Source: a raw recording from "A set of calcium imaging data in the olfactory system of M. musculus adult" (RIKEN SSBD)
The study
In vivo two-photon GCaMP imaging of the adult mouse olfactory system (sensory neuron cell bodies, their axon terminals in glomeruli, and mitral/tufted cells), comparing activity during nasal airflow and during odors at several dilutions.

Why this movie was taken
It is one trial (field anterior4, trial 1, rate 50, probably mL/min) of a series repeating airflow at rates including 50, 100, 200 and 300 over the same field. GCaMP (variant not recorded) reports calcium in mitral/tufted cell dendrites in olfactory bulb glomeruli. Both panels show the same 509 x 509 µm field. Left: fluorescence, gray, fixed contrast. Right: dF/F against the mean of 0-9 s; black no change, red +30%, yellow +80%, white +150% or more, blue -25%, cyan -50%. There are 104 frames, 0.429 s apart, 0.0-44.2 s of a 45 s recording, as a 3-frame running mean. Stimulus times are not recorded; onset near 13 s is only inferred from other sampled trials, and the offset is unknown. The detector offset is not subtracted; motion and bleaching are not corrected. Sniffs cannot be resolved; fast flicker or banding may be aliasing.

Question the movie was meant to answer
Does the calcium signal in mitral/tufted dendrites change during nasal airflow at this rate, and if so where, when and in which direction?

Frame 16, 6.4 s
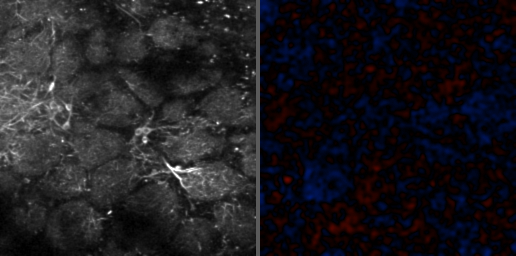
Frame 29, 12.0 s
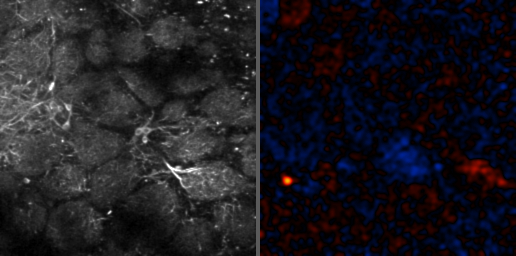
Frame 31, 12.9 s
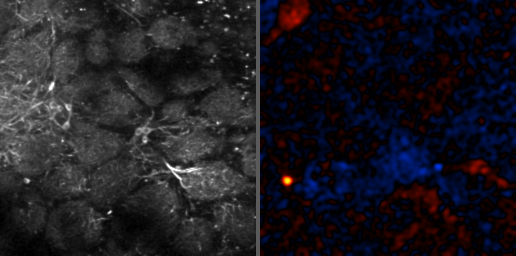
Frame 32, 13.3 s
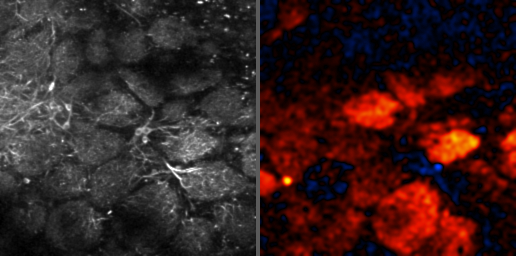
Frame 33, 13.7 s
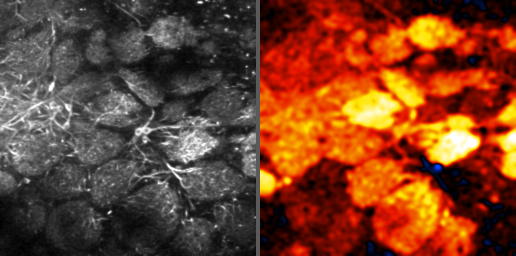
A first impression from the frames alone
Glomeruli that burst spontaneously before onset tend to be the ones suppressed afterwards. Seen: the thick-trunk tuft (7.3-12.9 s), two small glomeruli beyond the ring-like cells (about 7.3-11.2 s), and two lower-left glomeruli (3.4-4.7 and 7.3 s) rise before onset. All lie below their mean after the common excitation. The leading tuft shows little burst activity beforehand yet exceeds +150%. There are exceptions: an upper glomerulus with a weak rise at 11.2 s is still strongly excited. Inference: ongoing activity may mark glomeruli with strong tonic drive available to lose, or depressed synapses that recruit poorly. Bursts before 9 s also inflate the baseline, so part of the relation could be arithmetic.

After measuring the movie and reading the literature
Glomeruli with restless baselines fall most during airflow
In one patch of one mouse's smell centre, glomeruli whose activity wavered most before air was blown into the nose tended to be excited less by the air and to fall lower afterwards, though with many exceptions.

Before the air arrives this field is restless. The thick-trunk tuft, two glomeruli beyond the ring-like cells and two at lower left brighten and fade on their own, as the first reader said. At about 13 s nearly the whole field is excited; from about 17 s much of it lies below its starting level.

The proposed link exists as a tendency. Of the 8 most fluctuating of 25 glomeruli, 5 are among the 8 deepest falls and 5 among the 8 weakest peaks; 2.6 are expected by chance. The rank correlation is -0.66 with peak and -0.68 with late level, and stays near -0.6 without the named glomeruli. Exceptions are plain: two bursting glomeruli were first excited by 86 and 152%, and one lower-left glomerulus only dipped briefly.

In five other movies of the same field the sign repeats, but only two are individually significant for the late level, and the peak relation is absent at higher flow. What survives best is a held-out test: fluctuation in three rate-50 trials predicts the fall and the peak in the fourth, in four of four trials, even on blind tiles with a spatial null (rho -0.26 to -0.51). Baseline arithmetic cannot do that alone. It makes the link a stable property of each glomerulus.

It is not shown to be a matter of the moment. Trial-by-trial bursting within a glomerulus predicts neither fall nor peak, which goes against depressed synapses. Glomeruli that start higher fall further in 18 of 25, but 14 of 25 do so in a control epoch without airflow. Lingering excitation in well-driven glomeruli explains part of the late relation, notably in trials 2 and 4.

One detail is more striking but narrow. Glomerulus B8 starts anywhere from 20 to 28 and ends at 17 in five of five trials, although it wanders at the end of the recording. LR25 also narrows, from 34-50 to 28-32. A third candidate, B11, failed the no-airflow control, and the other deep fallers show no clean floor. The trunk tuft fell 35% when raised and 6% when already low. Silence, inhibition and loss of excitatory drive are all untested here.

The record is silent on this and the probable source paper could not be read. Inhibition of spontaneously active bulb cells is known, and the nearest paper I opened found that background rate does not by itself set response type. Stable differences in basal activity are also known. What is left is a modest ranking in one field of one mouse, close to expected.

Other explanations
1. Glomerulus identity or imaging depth (trait): weakly airflow-driven glomeruli happen to be the spontaneously active ones. Cross-trial prediction supports a trait; within-glomerulus tests do not support a state effect. Largely the same as the best explanation; about 60% that nothing beyond this is needed.

2. Residual excitation: strongly driven glomeruli stay raised late. Peak and late correlate at 0.43-0.93. CV-late controlling for peak: -0.48, -0.10, -0.57, -0.17 in the four rate-50 trials, -0.55 and -0.43 at 100 and 200. A real contributor, about 35% as the main one.

3. Baseline arithmetic and regression to the mean: the relation weakens with a low-percentile baseline (trial 2 -0.47 to -0.27, trial 4 -0.53 to -0.30), and 14 of 25 control glomeruli show start-dependent falls without airflow. Held-out prediction survives. A contributor, about 15% as main cause.

4. Depressed synapses after a burst: predicts smaller peaks on burstier trials; not seen (+0.15, p=0.15). About 5%.

5. Bleaching, focus, drift, or display processing: drift 0.4 px or less; deepest fallers partly recover at 26-31 s (+11 to +35%). About 3% for the fall itself. The 3-frame averaging and smoothing inflate frame-to-frame likeness but act equally on all glomeruli; black-level subtraction in the display can enlarge percentage changes in dim ones such as B8, LL21 and LL22. Brightness itself is uncorrelated with outcome.

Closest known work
Nearest opened: PMC3578271 (Homma 2013, passages read). Same: spontaneously firing bulb cells inhibited by a nasal stimulus, 4 of 7 with rebound. Differs: odor, single juxtaglomerular cells; it finds background rates of activated and inhibited cells overlap considerably, so background rate alone does not set response type. That speaks against a strong form of this claim.

PMC13116878 (2026, passages read). Same: glomeruli differ stably in basal activity, said to permit graded decreases. Differs: awake, ratiometric; no ranking by fluctuation against airflow suppression in passages read.

PMC8059884 (2021, passages read). Same: mitral/tufted suppression usually with loss of ongoing glutamate drive. Differs: odor, no ranking by prior activity.

PMC11908152 (2025 preprint, passages read). Same: excitation and suppression coexist across glomeruli; the model suppresses spontaneously active inputs. Differs: odor concentration.

PMC5179112 (abstract only): respiration-linked excitation then inhibition.

Left as new: the modest ranking of glomeruli by pre-stimulus fluctuation against airflow peak and late fall, in one field.

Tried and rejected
Raw brightness as predictor: rho about 0. Shot noise: split-half CV gives the same. Size, brightness and row partials: trial 1 relation persists (late -0.50, peak -0.65). Trial-by-trial bursting: no significant effect. Pre-onset drift control: 0.02 on the mean but -0.77 in trial 4 and +0.52 in trial 3, so single trials are fragile. Weak- vs strong-peak split: CV 3.4 vs 2.7%, p=0.02, modest; CV-late within the weak-peak group -0.40, p=0.22. Without named glomeruli at rates 100 and 200 the peak relation is +0.19 and late -0.30 and 0.01. Same-trial tiles are not significant for late fall from the last pre-onset level in trials 2 and 4 (P=0.07, 0.19). My first draft's floor in three glomeruli: B11 failed the no-airflow control, and near-zero slopes alone did not discriminate for LR25, B11 or trunk. Slope-near-zero also picked P23, which has almost no range. Not opened: second rate-200 trial and the rate-300 trial (five-movie limit).

